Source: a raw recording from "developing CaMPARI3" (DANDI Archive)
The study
CaMPARI is a fluorescent calcium sensor that violet light converts permanently from green to red while calcium is high, marking active neurons. It also dims reversibly on binding calcium (opposite sign to GCaMP). To develop CaMPARI3, the authors expressed CaMPARI1 and candidate variants in mice with viral vectors and compared them by two-photon imaging of the living visual cortex.

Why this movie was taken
It is one recording of variant 15, delivered by retro-orbital PHP.N-capsid virus, in living mouse phpV15-1 (P60), 130 µm deep by the recording's name, 950 nm excitation. It was recorded during visual stimulation, but stimulus type and timing are not stored. Left: fluorescence, darker when calcium rises. Right: same area, fall below each pixel's 85th percentile in this clip, in noise units; dimming is white. 150 frames, 0-59.6 s, 12 raw frames (30 Hz) averaged per frame; a cropped, smoothed excerpt chosen using the authors' traces, not at random. No motion or bleaching correction is stated; flickering mottle is noise, and movement, bleaching, stray light or vessel shadows can also show. Scale not recorded; view may be rotated or mirrored. No structures are labelled.

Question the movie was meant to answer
Does the variant's fluorescence change during visual stimulation, and if so where, when and for how long?

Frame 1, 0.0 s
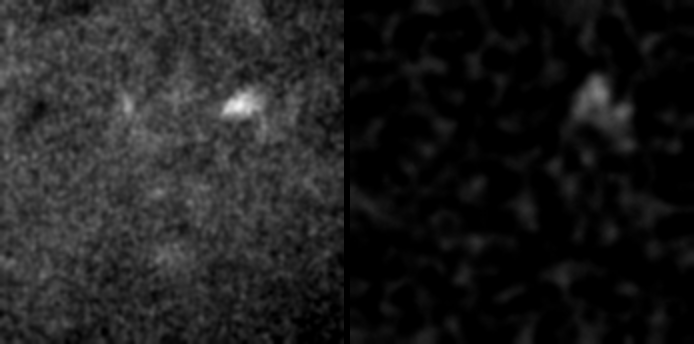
This is upper visual cortex in a living mouse, probably superficial layer 2/3 at 130 µm, where neurons receive visual input relayed through thalamus and cortex. Retro-orbital virus has delivered CaMPARI variant 15 through the bloodstream, so expression is probably scattered across many cells and the fine processes between them. When a neuron fires, voltage-gated channels admit calcium; in CaMPARI, calcium-bound calmodulin grips its partner peptide and alters the fluorescent protein, dimming it until calcium is cleared. This recording probes that reversible dimming during visual stimulation, not the permanent violet-driven conversion.

At the start, one compact structure, possibly a neuron's cell body or part of one, stands out above a weak, diffuse background that probably mixes neuropil and out-of-focus cells. It is already somewhat below its own bright level: the dimming map shows a moderate patch over its upper edge and beside it, well above the scattered mottle. Calcium may therefore be modestly raised here. However, the patch is lopsided, sitting to one side of the brightest part, so a slight shift of the tissue could also produce it. The rest of the field shows no coherent response. One frame cannot separate these explanations; a dimming that recovers in place would favour calcium.

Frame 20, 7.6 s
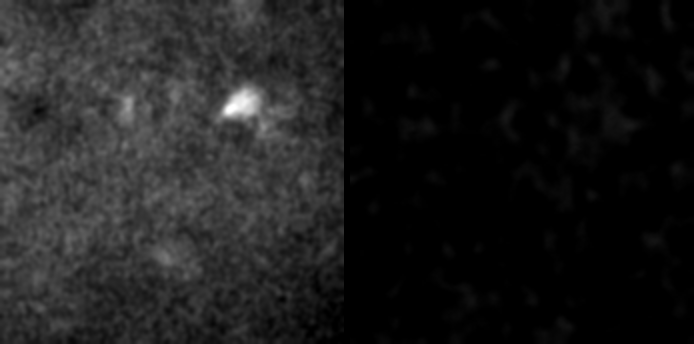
The candidate neuron is probably returning toward resting calcium after a bout of activity already under way when the clip opened. Its dimming first consolidates over the bright structure, at about 1.2 s, then weakens by 2.4 s and is gone by 4.0 s, while the structure brightens in the same place. This is what reversible CaMPARI would do as pumps and exchangers clear calcium and calmodulin releases its partner peptide. Dimming that settles over the structure itself makes the sideways shift raised earlier less convincing, though a change in focal depth could still brighten it.

A dimmer neighbour, perhaps a process or another cell, also becomes clearer by 4.0 s, then fades by 7.6 s. The surrounding tissue is near its bright level around 4-5 s and dips diffusely afterwards, deepest around 6.5 s. The main structure loses a little brightness with it, around 6.8 s, and starts to regain it by 7.6 s; no patch over it stands clear of the mottle. A change shared this widely could come from neuropil calcium, blood volume or slight movement, and gives no separate response of the neuron. Without stimulus times, the initial recovery cannot be tied to a stimulus ending.

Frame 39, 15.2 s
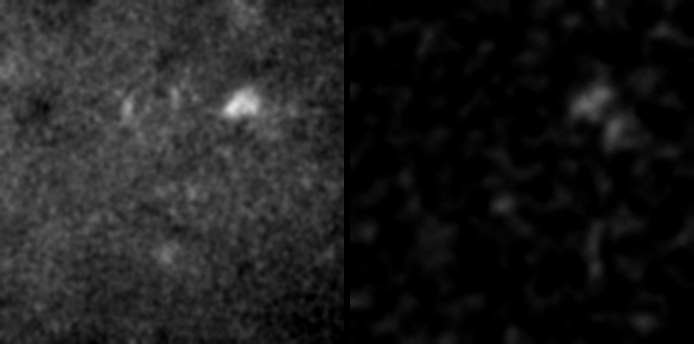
The candidate neuron has probably passed through a brief second bout of activity after roughly ten seconds near its resting level. Through about 13.6 s it stays bright, apart from shallow dips shared with the tissue. It then dims in place from 14.0 s, is faintest at 14.8 s with roughly a quarter of its brightness above the surround lost, and is just beginning to recover at 15.2 s. A separate patch of dimming covers the fainter structure beside it, which had been clear from 10 to 14 s and now nearly disappears. An onset within about a second fits spikes opening voltage-gated channels, with calcium then loading the sensor. The pair could be a cell body and its process sharing one rise, or two neighbours driven together; the frames cannot say.

The whole field fades over the same second or so, reaching its low at 14.4 s, slightly before the main structure does; neuropil calcium, blood volume or slight movement could supply that part. The small bright spots farther away keep their contrast throughout, which argues against bleaching or a uniform loss of light. A small focal shift could still dim these two structures; recovery in place would weaken that explanation.

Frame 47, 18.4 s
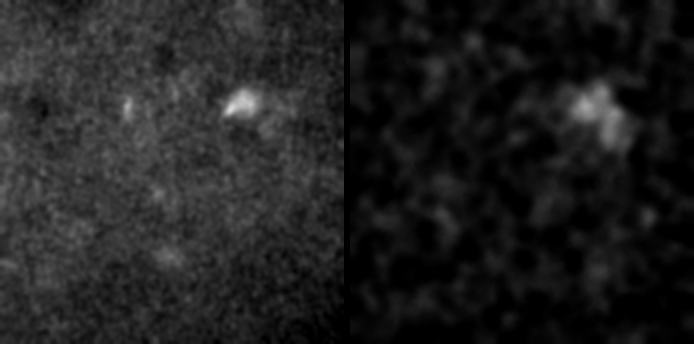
The candidate neuron and its faint neighbour have probably entered another calcium rise, but this one sits on a change shared by the whole field. The dimming seen at 15.2 s weakens within half a second and is nearly gone by 16.4 s, as both structures brighten. That recovery in place would fit a brief calcium transient being cleared. However, the bright structure becomes more pointed as it recovers, and the small spots farther away change relative brightness, so the "second bout" I proposed may partly be a focal shift.

From 16.4 to 17.2 s the tissue is near its bright level. By 18.0 s it dims broadly, most strongly over the pair, and their dimming deepens and sharpens at 18.4 s. A shared loss of light would cost the bright structure most in absolute terms, but it explains the strong dimming of the faint neighbour less well, favouring some local calcium. Neuropil activity, blood volume or movement could supply the diffuse part.

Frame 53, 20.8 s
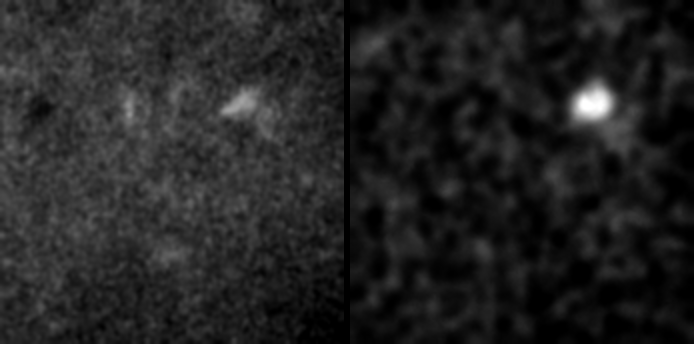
The candidate neuron is probably accumulating calcium, with the strongest dimming so far. From 18.4 to 19.6 s the faint neighbour partly recovers, while the main structure's dimming persists with about a third of its brightness above the surround lost. From 20.0 s its loss deepens with each frame, passing half by 20.8 s, without the structure moving away. A climb over about a second fits repeated spikes admitting calcium faster than pumps and exchangers remove it, together with the sensor's own binding kinetics.

The neighbour's recovery does not last: it fades again as the main structure climbs, and by 20.8 s it has lost about half of its own brightness too. That renewed agreement suits one cell with a connected compartment, or two cells driven together, although the pause before it shows that they do not move in perfect lockstep. The surrounding tissue never regains its bright level here and darkens to its lowest so far by 20.8 s, so part of the pair's loss is shared. The nearest distant spots keep their contrast, however, and the main structure loses far more than the tissue, so a uniform loss of light cannot explain it; a focal shift could still contribute.

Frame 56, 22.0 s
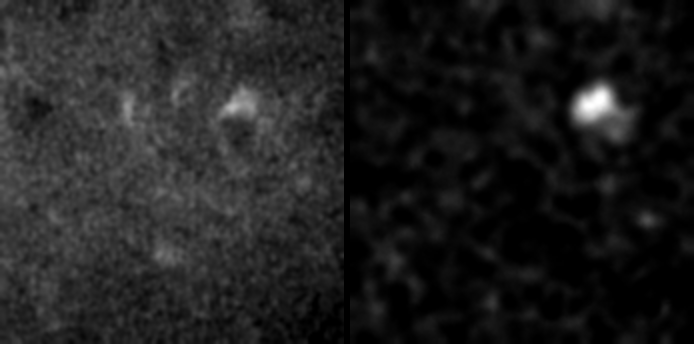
The candidate neuron is probably holding its calcium high, with entry and clearance roughly balanced. Its dimming peaks around 21.2-21.6 s, with nearly 60% of its brightness above the surround lost, and has eased only slightly by 22.0 s, so the response has lasted well over a second since its steep climb. The surrounding tissue regains only part of its brightness meanwhile, so a shared change still contributes, but distant spots remain distinct and light is not simply lost everywhere. The faint neighbour makes a weaker patch because it has less light to lose; relative to its own resting brightness it is down by about half, close to the main structure, so the two are in step here.

The optical section has probably shifted somewhat too. The bright structure changes from a slanted streak to a cap over a dark round area, and a curved structure nearby becomes clearer by 21.6 s. The dark area could be a nucleus with little sensor, making the bright part and perhaps the neighbour two sides of one cell's cytoplasm, or it could be a small vessel. Some of the dimming may therefore be signal leaving focus.

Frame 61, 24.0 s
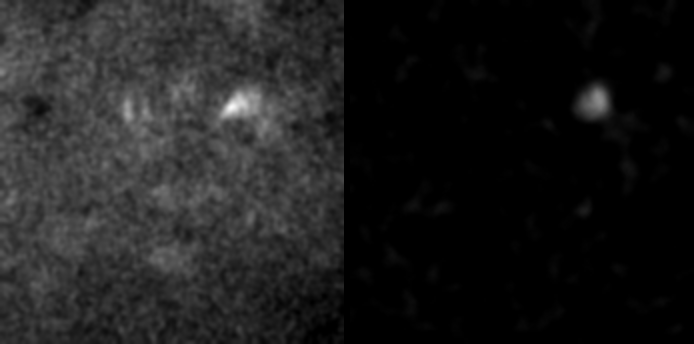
The candidate neuron is probably clearing calcium now, after holding it high for roughly two more seconds. Its dimming stays near peak through 22.8 s, eases slightly at 23.2 s, then drops clearly at 23.6 s and again at 24.0 s as the structure brightens in place. This would fit firing that slows, so that pumps and exchangers outpace entry and the sensor releases its calcium; the residual dimming, still about a third of the structure's brightness above the surround, says recovery is incomplete. The faint neighbour's patch disappears from the dimming map first, but it is a dimmer object: relative to its own brightness it is still well short of rest and only slightly ahead of the main structure. The pair therefore recovers nearly together, which leaves one cell with two compartments as plausible as two cells.

The bright structure regains its slanted shape by 22.8 s while its dimming is still strong, so the focal shift I raised at 22.0 s cannot easily account for the whole response. However, the surrounding tissue also brightens markedly at 23.6-24.0 s, and a second thin streak emerges beside a distant one, so shared light change or movement probably speeds the apparent recovery.

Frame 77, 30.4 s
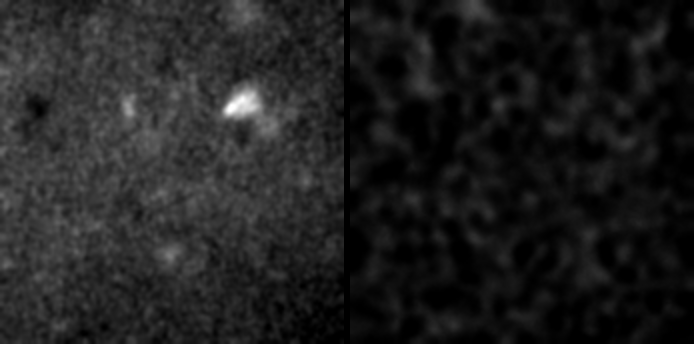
The candidate neuron has probably finished clearing its calcium and returned to rest, after a pause on the way. Its recovery reaches a shoulder at 24.4 s and slips back slightly by 25.2 s, as the whole tissue darkens briefly; the dimming then shrinks at 26.0 s and is gone by 27.2 s, while the structure brightens in place to its fullest around 28.4-29.2 s. The faint neighbour is ahead by now, nearly at rest by 24.8-25.2 s, dips a little around 26 s and is clear again by 28.4 s. The whole episode lasted roughly nine seconds, with a recovery of three to four. Such a slow tail could reflect waning spikes, gradual calcium extrusion or slow release by the sensor: purified CaMPARI1 frees its calcium at about 0.29 per second, a time constant near 3.4 s [PMC6202339], although variant 15 may differ. The frames cannot separate these.

At 30.4 s the whole field darkens almost as far as it did near 21 s, and the structure loses some brightness, yet no compact patch forms over it. Darkening of the tissue alone therefore does not imitate the earlier response, which strengthens the case for local calcium, although a focal shift remains possible.

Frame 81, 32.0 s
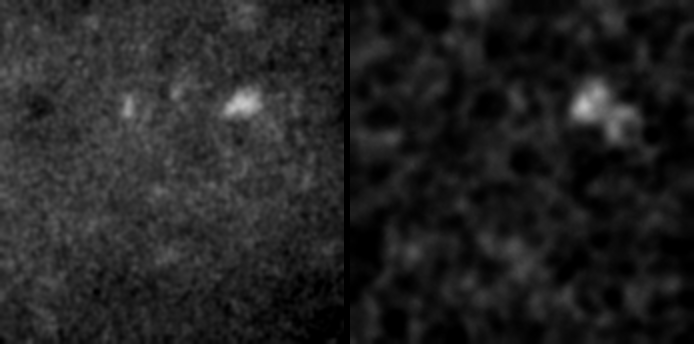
The candidate neuron and its faint neighbour are probably starting another calcium rise, about three seconds after the last one cleared, but the optical section seems to be moving too. A weak trace over both structures at 30.8 s becomes a compact pair of dimmings by 31.2 s. The main structure then deepens faster through 32.0 s, losing fluorescence in place, while the neighbour almost disappears. This steady climb would fit repeated spikes admitting calcium faster than it is cleared. Their near-simultaneous onset revives the possibility of a shared rise in connected compartments, though two cells driven together remain equally plausible.

The nearest distant spot stays distinct, so light is not simply lost everywhere. However, a thin streak emerges beside it while another spot, far below the pair, fades into weak diffuse dimming. Such opposite changes suggest a focal shift, so part of the pair's dimming may be signal leaving focus; recovery in place would again help separate these.

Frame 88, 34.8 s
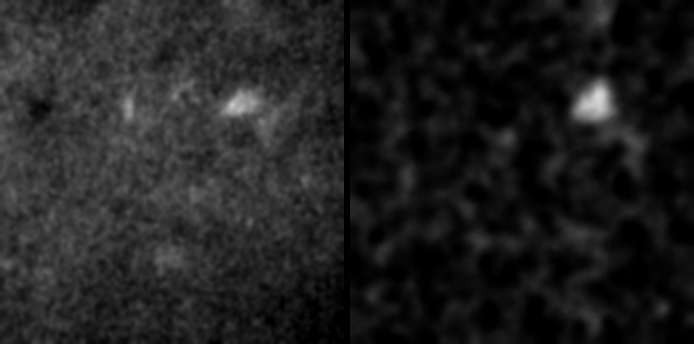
The candidate neuron is probably holding its calcium high again, with entry and clearance near balance. Its dimming keeps deepening to a peak around 33.6-34.0 s, when about half of its brightness above the surround is lost, then eases only slightly by 34.8 s, so this rise has already lasted about four seconds. A plateau like this would fit sustained firing, or a slow release of calcium by the sensor after firing has waned.

The faint neighbour is dimmest around 32.4-32.8 s, when it has lost about two thirds of its own brightness, and then recovers slowly; its patch shrinks to a thin oblique trace by 34.0-34.4 s, but at 34.8 s it is still well below rest. It thus peaks about a second before the main structure. The distant spot far below the pair fades and partly returns over the same period, and the surrounding tissue stays dark, regaining only a little. Part of the neighbour's dimming may therefore be a focal shift. The main structure follows a different course, deepening while that spot begins to return, which favours local calcium there; a shared rise in connected compartments remains possible but is not shown.

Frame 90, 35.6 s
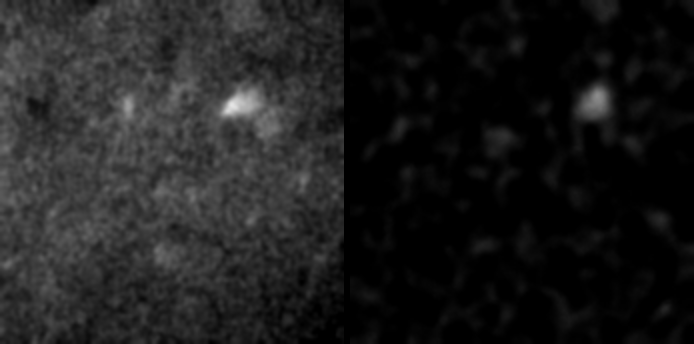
The candidate neuron has probably begun clearing its calcium, ending a plateau of two to three seconds. Its dimming eases only slightly by 35.2 s, then drops clearly by 35.6 s as the structure brightens in place. That fits firing that has slowed or stopped, so that pumps and exchangers outpace entry and calmodulin releases its partner peptide. Recovery is incomplete: a moderate patch remains, strongest toward the structure's upper side, which could reflect lingering calcium or a slight offset in tissue position.

The surrounding tissue also brightens over the same interval, and the faint neighbour becomes distinct again, so a shared change in light or focus probably exaggerates the speed of recovery. However, the distant spots change little, and the compact patch outlasts the diffuse dimming, so local calcium still best explains what remains. As after the previous episode, the main structure lags its neighbour, which keeps separate cells or compartments plausible.

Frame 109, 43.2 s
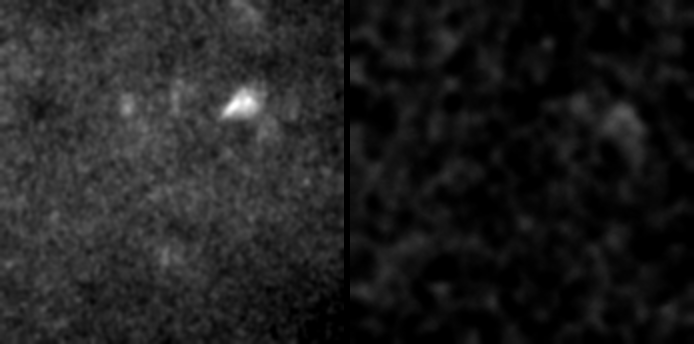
The candidate neuron has probably finished clearing its calcium and returned to rest, ending an episode of roughly seven to eight seconds. Its recovery pauses and slips back slightly from 36.0 to 36.8 s as the whole tissue darkens, leaving a moderate patch, which is gone by 38.0 s as the structure brightens in place to a plateau at about 38-39 s, slightly below its brightest earlier level. The last step coincides with the tissue brightening again, so shared light or focus probably makes it look abrupt; the previous episode ended through a similar pause. This episode began and ended about 11-13 s after the previous one. A repeated stimulus could produce that spacing: an earlier CaMPARI2 study in mouse visual cortex showed gratings drifting for 4 s with 8 s of blank between [PMC6202339]. However, the timing here is unknown and two episodes cannot establish it.

The main neuron then stays fairly bright while the field dims weakly from 40.8 s. By 43.2 s the faint neighbour fades under a weak patch of its own, as a thin streak again emerges near the distant spot. That pairing, also seen around 32.0 s, suggests that focal shift drives much of the neighbour's dimming, although weak calcium remains possible. Because the main structure loses only a little this time, such a shift alone poorly explains its earlier large responses.

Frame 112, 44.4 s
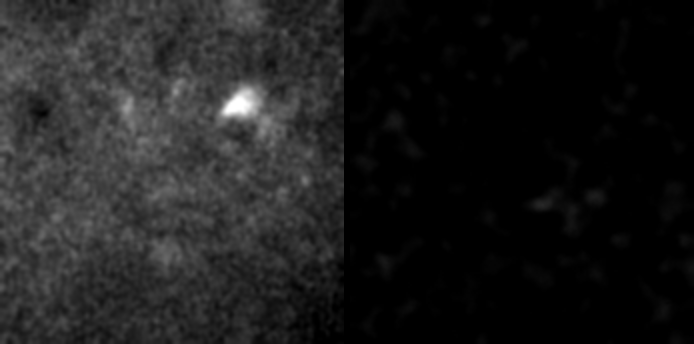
The candidate neuron is probably still at rest, with its calcium low and the sensor fully bright, about six seconds after its last episode cleared. It brightens slightly through 44.4 s with no dimming over it, but the whole tissue brightens with it, so this is mostly a shared change: neuropil calcium falling, blood volume, focus or light.

The faint neighbour's weak patch shrinks at 43.6 s, breaks up at 44.0 s and is essentially gone by 44.4 s. It recovers in step with the field, so it gives little evidence of a calcium transient of its own. The thin streak remains faintly visible meanwhile, so the pairing with focal shift I drew at 43.2 s is looser than I said.

A small dark spot far from the pair stands out more as its surroundings brighten, which would fit a vessel or an unlabelled cell. The faint dimming left in the tissue below the pair is too weak to call a response.

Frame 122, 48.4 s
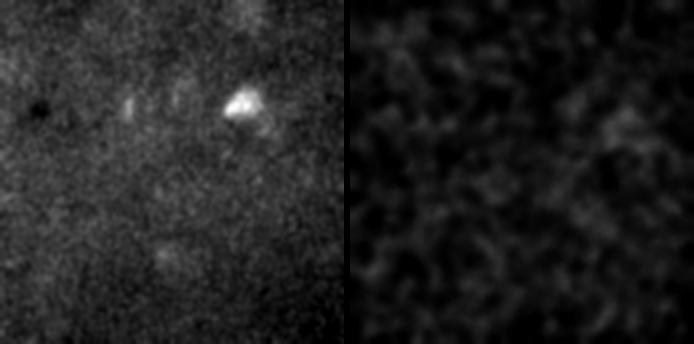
The candidate neuron is probably still near rest, about ten seconds after its last episode cleared, while a weak change shared by the whole tissue passes over it. The field is brightest at 45.2-45.6 s, when the dimming map is almost empty, then darkens diffusely from 46.4 s, eases slightly at 47.6 s and darkens further by 48.4 s. Falling neuropil fluorescence from many weakly active processes could do this, but so could blood volume, light or focus.

The main structure loses only a little brightness and has no compact dimming over its centre. The faint neighbour, clear at 45.6 s, has faded under a weak, ragged patch by 48.4 s, barely above the surrounding mottle. Meanwhile the main structure becomes more compact, so a small focal shift could explain both.

The 11-13 s spacing I noted at 43.2 s predicted another rise near 42-44 s, and none came; regular stimulus-locked firing is now less convincing, although cortical neurons often skip trials.

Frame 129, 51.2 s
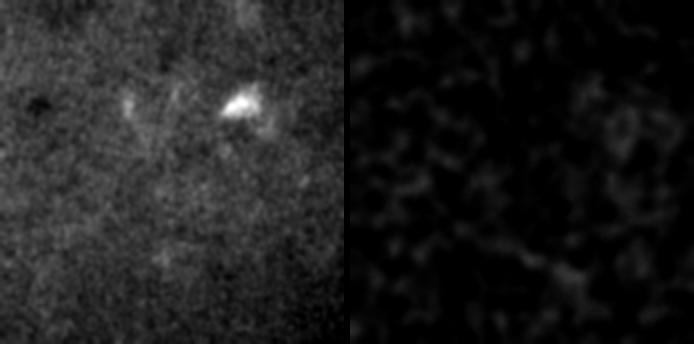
The candidate neuron and its faint neighbour probably pass through a brief, modest dip, less convincing as calcium than the main neuron's earlier long episodes. Dimming gathers over both by 48.8 s, is strongest around 49.2-49.6 s, then declines gradually through 51.2 s as both brighten in place; each has by then regained only half or somewhat more of what it lost. A short burst of spikes, followed by slow clearance, could do this. However, at its deepest the main structure has lost only about a quarter of its brightness above the surround and the neighbour about two thirds of its own, and a third, weaker patch lies in line beyond it; a small focal shift or vessel movement could affect adjoining structures this way. The distant spot far below the pair also blurs meanwhile, and the whole tissue darkens and partly recovers, favouring a shared contribution.

The thin streak beside the other distant spot is absent when the neighbour is dimmest and emerges by 50.8 s as it recovers, so my 43.2 s pairing no longer holds. A faint line of dimming now appears in the tissue below, possibly a vessel edge or process shifting.

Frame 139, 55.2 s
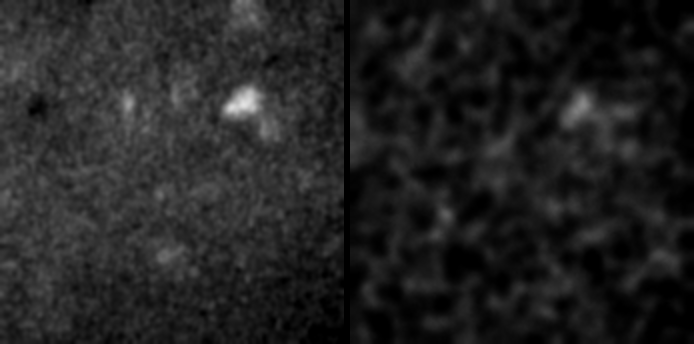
The candidate neuron has probably rested with low calcium for about two seconds, and may be starting another rise at 55.2 s. From 52.0 to 54.0 s it stays bright with almost no dimming anywhere. The faint neighbour is visible throughout, so both recovered from the dip around 49 s. The line of dimming I noted below them vanishes by 52.0 s, so it was brief and gives no sign of a lasting process or vessel change.

The main structure then falls quickly after 54.0 s, losing about a quarter of its brightness above the surround by 55.2 s. The loss covers most of the structure, although the patch in the dimming map is strongest on the side away from the neighbour, and the pointed end there retracts slightly. Spikes admitting calcium could begin this way, as fast as the climb near 20 s. But the whole tissue darkens over the same second, so a shared change with a small tissue or focal shift could explain much of it. The neighbour loses less and remains visible, and the distant spots persist, which argues against a uniform loss of light. Further deepening over the whole structure would favour calcium.

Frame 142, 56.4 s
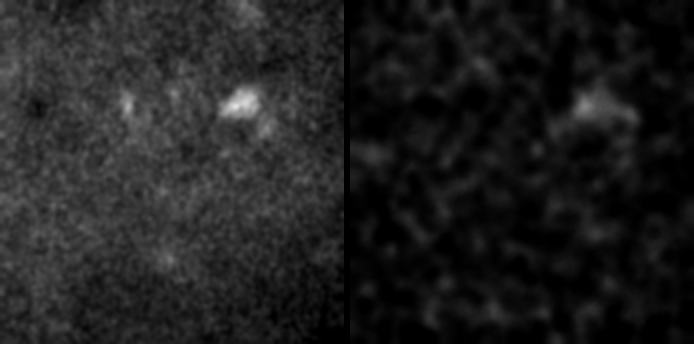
The candidate neuron probably has only a modest calcium rise here, because the episode that may have begun at 55.2 s levels off instead of growing. Its dimming deepens only slightly, to a little over a quarter of its brightness above the surround, and holds there through 56.4 s, about half the loss reached in the earlier plateaus. From 56.0 s the patch broadens across the structure's upper side and reaches the tissue beside the faint neighbour, while its strongest part stays at about the same level.

The structure's pointed end, which had retracted, extends again as dimming there lessens and the opposite edge dims. The neighbour stays visible, with dimming along its edge rather than over it. Fluorescence exchanged between two sides suggests a slight sideways or focal shift on top of the response. Such an exchange does not by itself account for the net loss, which persists over the structure as a whole. The surrounding tissue has regained only a little brightness by 56.4 s, so shared darkening still contributes to the patch, and calcium, focus and shared change cannot be separated here.

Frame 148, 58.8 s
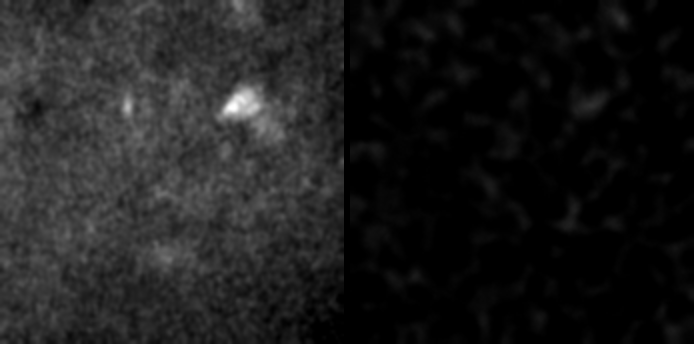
The candidate neuron is probably returning slowly toward rest after a modest calcium rise, as pumps and exchangers restore low calcium and the sensor regains fluorescence. Its dimming declines over about two and a half seconds, with a pause around 58 s. The part beside the faint neighbour fades first, by about 57.2 s, leaving a compact slanted patch over the main structure that is faint by 58.8 s, although only about half of the lost fluorescence has returned. Because this remnant lies over the structure and outlasts the edge dimming, a calcium rise with some movement fits better than a shift alone. The slow return also resembles the tails of the earlier episodes.

The optical section still seems to drift: the structure becomes more triangular, the neighbour broadens, and the distant spot narrows to a streak while a fainter one beside it fades. The whole tissue also brightens, so shared light or focus probably aids the recovery. This weaker episode supports the variant's response less firmly than the plateaus near 21 and 34 s.

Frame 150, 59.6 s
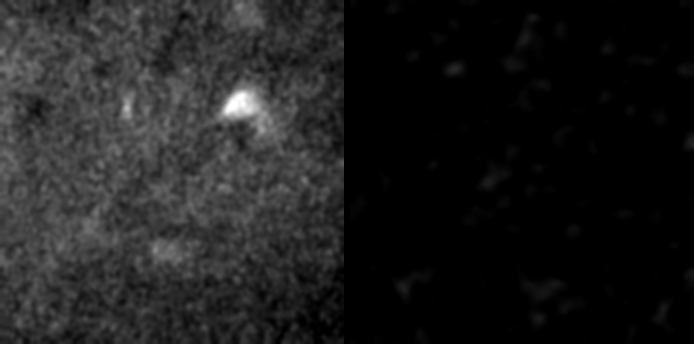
The candidate neuron has probably returned to rest, with its calcium low and the sensor near full fluorescence. The last trace of dimming over it is faint by 59.2 s and absent at 59.6 s, while the structure is nearly as bright as after earlier recoveries, so bleaching cannot explain its earlier losses.

The structure now forms a cap over a dark area, with the faint neighbour curving off its side, much like the view at 22.0 s. Because neither dims now, the focal shift I blamed for part of that response probably contributed less than I suggested. The joined outline again permits one cell around a nucleus, or a cell body with a process.

Overall, variant 15 probably reported two calcium episodes here, around 18-27 s and 30-38 s, strongest in absolute terms in one structure, with the faint neighbour losing a similar share of its own brightness. Weaker dips are ambiguous, and without stimulus times none can be called visually evoked.

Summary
In upper visual cortex, spikes open voltage-gated calcium channels. Calcium-loaded calmodulin then grips its partner peptide and dims the sensor until pumps and exchangers clear the calcium. Here, one bright structure, probably all or part of a neuron's cell body, did this most convincingly. It was already modestly dimmed at the start and recovered by 4 s, then stayed near rest until a brief, ambiguous dip deepest at 14.8 s. Its strongest episode ran from about 18 to 27 s: a steep climb near 20-21 s to a loss of nearly 60% of its brightness above the surround, a plateau until about 23 s and a slow, stepped return. A second, from about 30 to 38 s, reached about half near 34 s. Both ended with fluorescence restored in place, so bleaching cannot explain them. Weaker dips around 49 s and 55-59 s, each about a quarter, mixed possible calcium with shared darkening and movement. A faint neighbour dimmed in both main episodes, losing a similar share of its own brightness. By 59.6 s both structures were bright, with no coherent dimming over them.

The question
The movie answers partly. Variant 15 fluorescence does change, probably reporting calcium in one main structure and perhaps its neighbour. The frames at 22.0 and 34.8 s show compact, strong dimming there while distant spots remain; 30.4 s shows the tissue dark with the structure still bright, and 59.6 s shows both bright again. The two clear episodes lasted roughly nine and seven to eight seconds, including slow recoveries. The frame at 0.0 s shows a weaker, lopsided change.

Whether vision drove any of this cannot be judged, because stimulus times are missing and spacing was irregular. Focal drift and shared brightness changes blur exact onsets. The excerpt was also chosen for its activity, so it cannot show how often cells respond.

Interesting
First, the main structure dimmed for several seconds and took three to four seconds to recover after its strongest episode. This could mean sustained firing, slow calcium extrusion or slow release by the sensor; purified CaMPARI1 frees calcium with a time constant near 3.4 s [PMC6202339], so the sensor alone could set such a tail if variant 15 is similar. I am fairly sure of the duration, not the cause; simultaneous patch recording with imaging of evoked spike trains would separate them.

Second, the faint neighbour shared both main episodes but not in lockstep: it partly recovered at 19-20 s while the main structure stayed dim, peaked about a second earlier in the second episode, and dimmed proportionally more around 43 and 49 s. It could be part of the same cell, a second cell, or a structure leaving focus. My confidence is low; a high-resolution z-stack with a structural marker, then volumetric imaging, would test this.

Third, the whole tissue repeatedly darkened, often slightly before the local dimming (14.4 s, and most clearly 30.4 s). Neuropil activity, blood volume or movement could do this; even calcium-insensitive GFP in mouse visual cortex appears to dim when gratings are shown, through changes in blood vessels [PMC12119086]. The dips are fairly clear, the link is not; a calcium-insensitive fluorophore, labelled vessels and pupil tracking could distinguish them.

